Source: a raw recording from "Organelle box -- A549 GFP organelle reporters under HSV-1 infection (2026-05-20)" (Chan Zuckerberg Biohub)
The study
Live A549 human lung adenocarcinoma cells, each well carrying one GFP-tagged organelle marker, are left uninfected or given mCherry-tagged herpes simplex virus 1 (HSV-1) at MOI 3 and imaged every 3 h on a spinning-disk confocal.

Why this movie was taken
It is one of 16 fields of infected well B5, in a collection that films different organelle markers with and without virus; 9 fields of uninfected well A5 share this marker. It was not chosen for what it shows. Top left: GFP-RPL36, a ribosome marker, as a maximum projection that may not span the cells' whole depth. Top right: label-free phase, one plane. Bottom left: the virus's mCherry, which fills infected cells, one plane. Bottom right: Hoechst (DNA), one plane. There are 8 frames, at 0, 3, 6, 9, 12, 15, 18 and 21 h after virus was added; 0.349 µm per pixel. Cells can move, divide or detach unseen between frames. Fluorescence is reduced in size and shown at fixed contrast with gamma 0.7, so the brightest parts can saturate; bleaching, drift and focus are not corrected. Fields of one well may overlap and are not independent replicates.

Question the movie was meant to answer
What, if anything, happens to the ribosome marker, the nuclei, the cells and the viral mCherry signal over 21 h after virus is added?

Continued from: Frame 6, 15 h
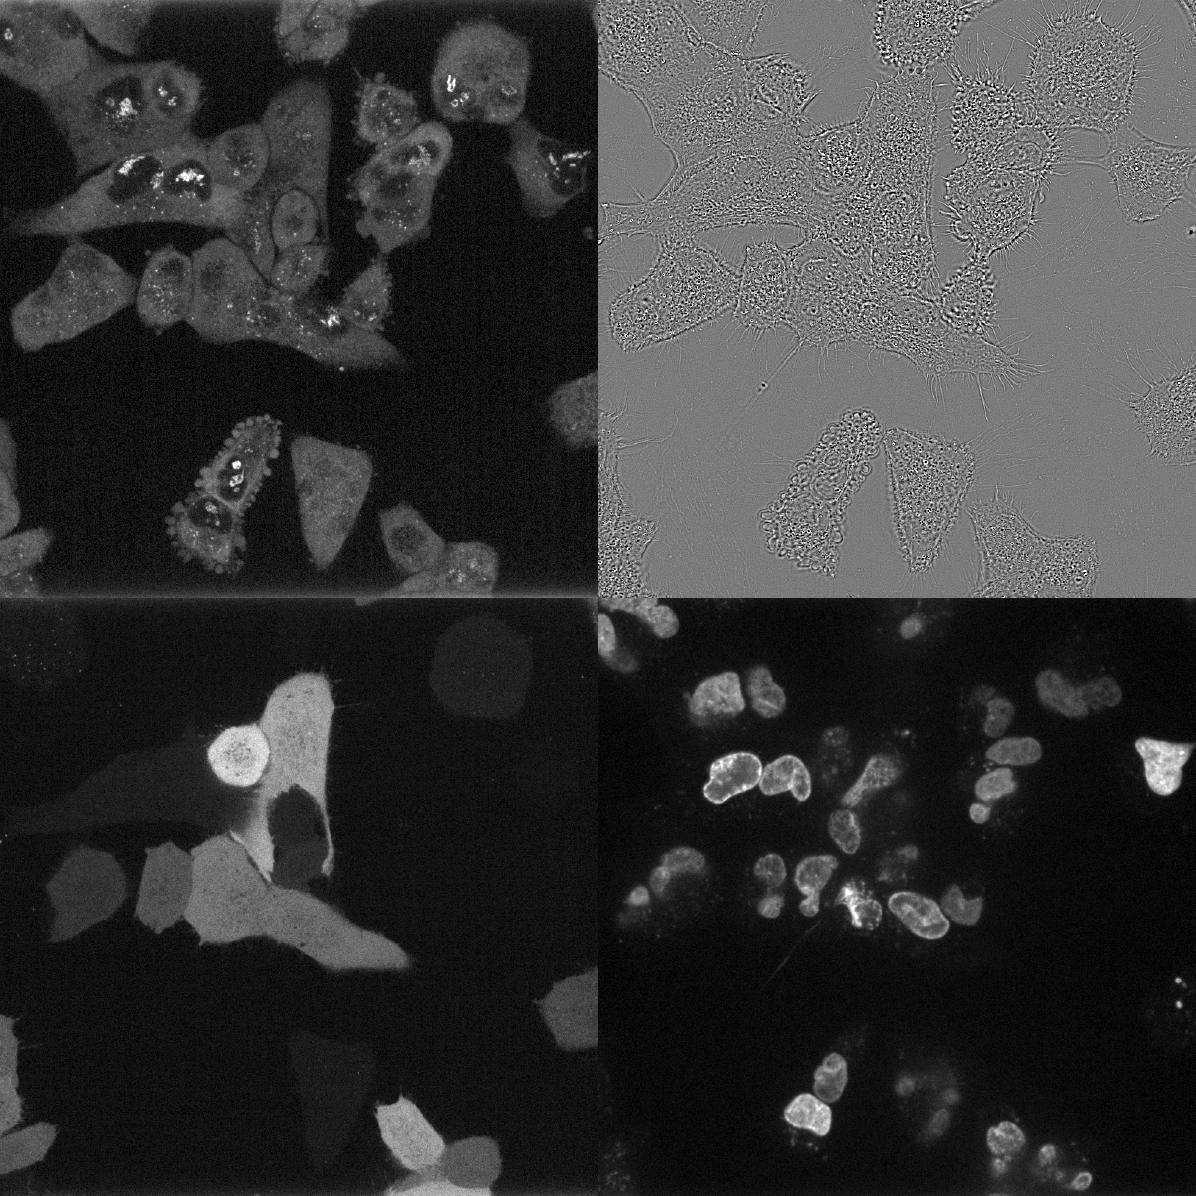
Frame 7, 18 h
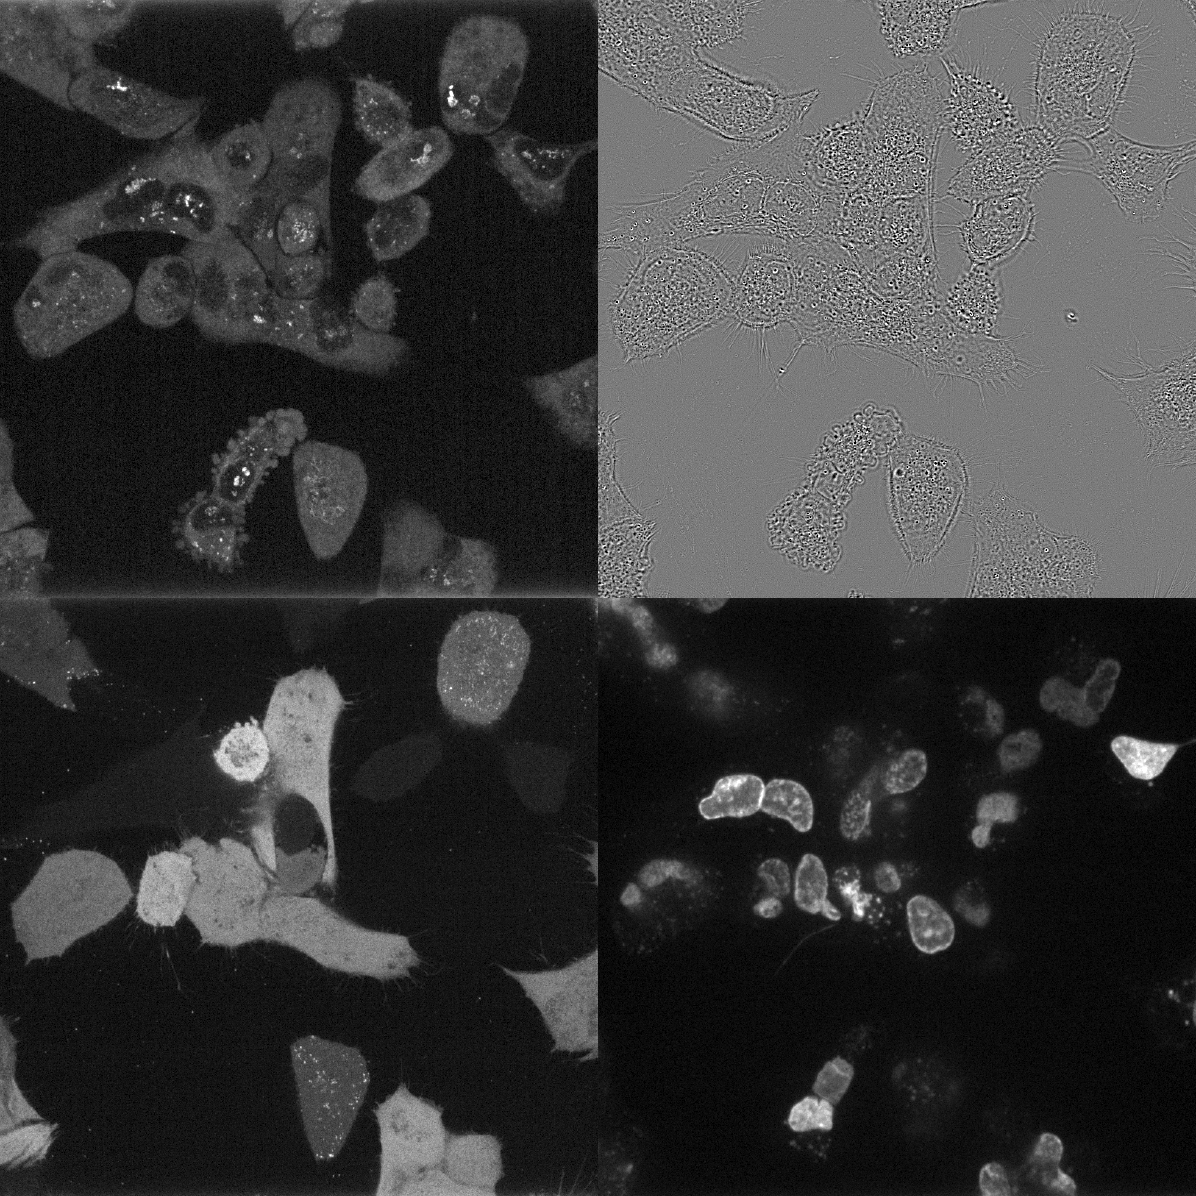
Expression is now catching up in cells that started late, while the two brightest early ones stop rising. The upper-right body and the wedge-shaped cell beside the blebbing one have gone from barely positive to clearly positive. The small cell beside the central cluster now equals its brightest members, and faint mCherry has appeared in the cells to the right. Bright mCherry puncta mark several of the newer cells, perhaps internalised or lysosomal reporter or virus-associated material.

Two cells enclosed by a bright one differ sharply in mCherry, so contact alone has not mixed their contents. The supposed fused pair, by contrast, has risen together to matching levels. A faint, incomplete seam crosses it, so fusion is likely but not proven.

The upper-right body shows its two nuclei at different stages in one evenly positive cytoplasm: one still has bright nucleoli, while the other is a dark, Hoechst-rimmed space with none. Nucleolar RPL36 loss therefore isn't set by reporter level alone and probably depends on events inside each nucleus. In the elongated cell, still only faintly positive, nucleolar RPL36 has broken into smaller, scattered pieces, a possible sign of nucleolar disruption.

The brightest rounded cell now blebs, and the clumped nucleus has shed more DNA fragments, probably degenerating. The first blebbing cell remains mCherry-negative.

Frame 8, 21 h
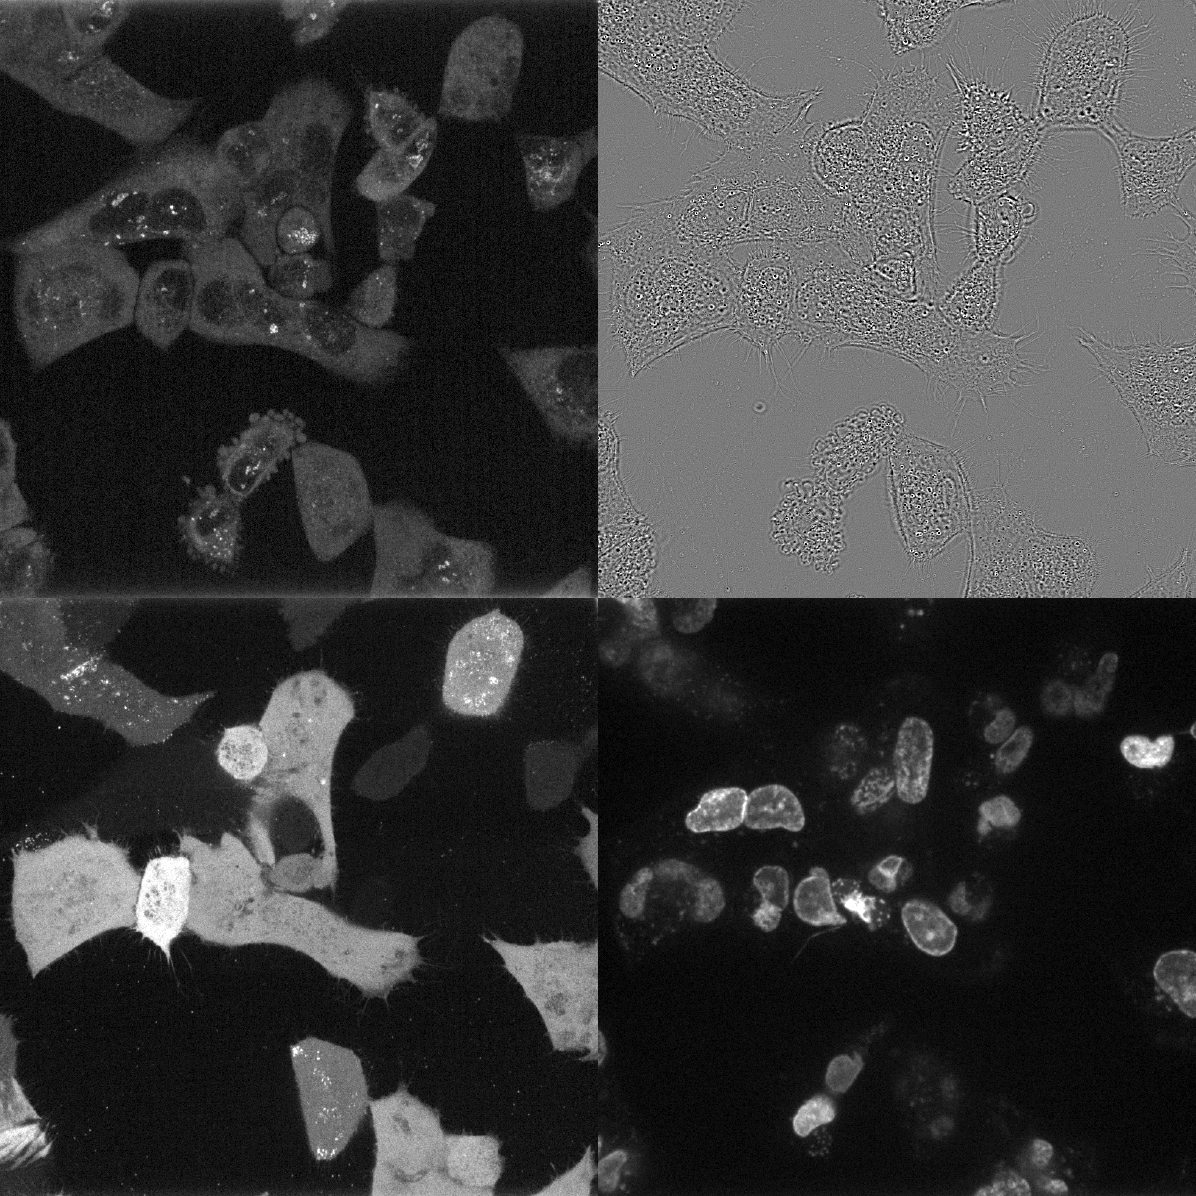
Late-starting cells are still building up viral protein, and nucleolar RPL36 is now disappearing from more nuclei. In the upper-right body the second nucleus has lost the bright nucleoli it still had at 18 h, as mCherry and puncta brighten, so both nuclei in that shared cytoplasm have now lost them, at least 3 h apart. The projection may miss some depth, so focus could contribute.

An upper-left cell had bright nucleolar spots and no detectable mCherry at 18 h, behind a sharp boundary with a positive neighbour. Its place now carries that neighbour's mCherry level, most of the boundary has gone, and the spots are lost. Fusion and mixing are plausible, though the neighbour may have spread over or replaced it. The elongated cell still has only faint mCherry, rimmed nuclei and scattered RPL36 pieces.

Some infected cells have spread again. The left cell has flattened to meet its bright neighbour, revealing dark nuclear areas without strong nucleoli, so rounding alone doesn't explain their weakness. The bright rounded cell has stopped blebbing, so its blebs were not terminal.

Small mCherry-free holes, probably vacuoles or excluded organelles, are more obvious in bright cells. The persistently blebbing cells remain mCherry-negative and keep bright nucleoli. I see no comparable persistent blebbing in two uninfected fields, so it may reflect infection below detection or a neighbour's effect.

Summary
A549 cells make RPL36 in the cytoplasm, build it into 60S subunits in nucleoli and export those subunits for translation. HSV-1 is known to use host ribosomes while its replication compartments reorganise the nucleus. At 0 h RPL36 filled nucleoli and cytoplasm in a nearly confluent sheet. Cells spread into gaps at 3 h, then contracted from 6 h, before any mCherry was detectable. mCherry appeared in a few cells at 9 h, strengthened by 12 h and reached many more cells by 15–21 h, so expression was strongly staggered; onset is known to vary by more than 3 h between cells (PMC5671993). Some neighbours probably fused, coming to share one outline and one mCherry level. Chromatin moved into rims around hollow spaces in some cells from 9 h, as expected for expanding replication compartments (PMC6832731). Nucleolar RPL36 weakened or fragmented mainly from 15 h, while cytoplasmic RPL36 persisted but dimmed. By 12 h the sheet had broken into islands, losing cells from view. Some infected cells flattened again by 21 h, so contraction was partly reversible.

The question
With the uninfected fields for comparison, this movie answers much of the question. mCherry is absent at 6 h, faint in a central cluster at 9 h, and present in most remaining cells by 21 h. The sheet breaks up (0, 6 and 12 h) and chromatin rims form (12–21 h). Two uninfected fields instead filled their gaps, gained nuclei and kept clear nucleoli to 21 h, and two more infected fields also contracted, so breakup and nucleolar loss go with infection rather than imaging alone. The typical nucleolar-to-cytoplasmic RPL36 ratio fell from about 2.4 at 0 h to 1.5 at 21 h, but stayed near 2.6–2.9 in the uninfected fields. HSV-1 is known to redistribute several nucleolar proteins (PMC3019417). Cytoplasmic RPL36 fell by about 36%, against 17% uninfected, so bleaching may explain only part. Nucleolar brightening before mCherry is not supported: typical brightness did not rise by 6 h, and controls varied as much. Why a few blebbing cells stay mCherry-negative is unresolved, and one infected and one uninfected well cannot exclude well effects.

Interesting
1. Two upper-right cells came to share one outline and even mCherry by 15 h, yet one nucleus lost its nucleolar RPL36 by 18 h and the other only by 21 h. Each nucleus may run its own viral clock even in shared cytoplasm. Confidence is moderate; fusion itself is unproven. Image membranes in 3D, and follow ICP4 or ICP8 with a nucleolar marker in each nucleus.

2. The elongated, two-nucleus cell keeps faint mCherry from 12 to 21 h, near a tenth or less of its bright neighbours' level, despite strong chromatin rims and scattered nucleolar RPL36. Infection may reshape its nuclei while late expression stalls, or reporter output may misrepresent viral progress. Confidence is moderate. Stain ICP4, ICP8 and a late protein in such cells, and test a viral DNA polymerase inhibitor.

3. A rounded cell with little mCherry lies between a bright cell's arms at 12 h and looks enclosed from 15 to 21 h; it shrinks, and its RPL36 gathers into bright clumps by 18 h. It could be engulfed, as in entosis, or wedged between lobes. Confidence is low. Use 3D membrane imaging, lysosomal markers and a ROCK inhibitor.

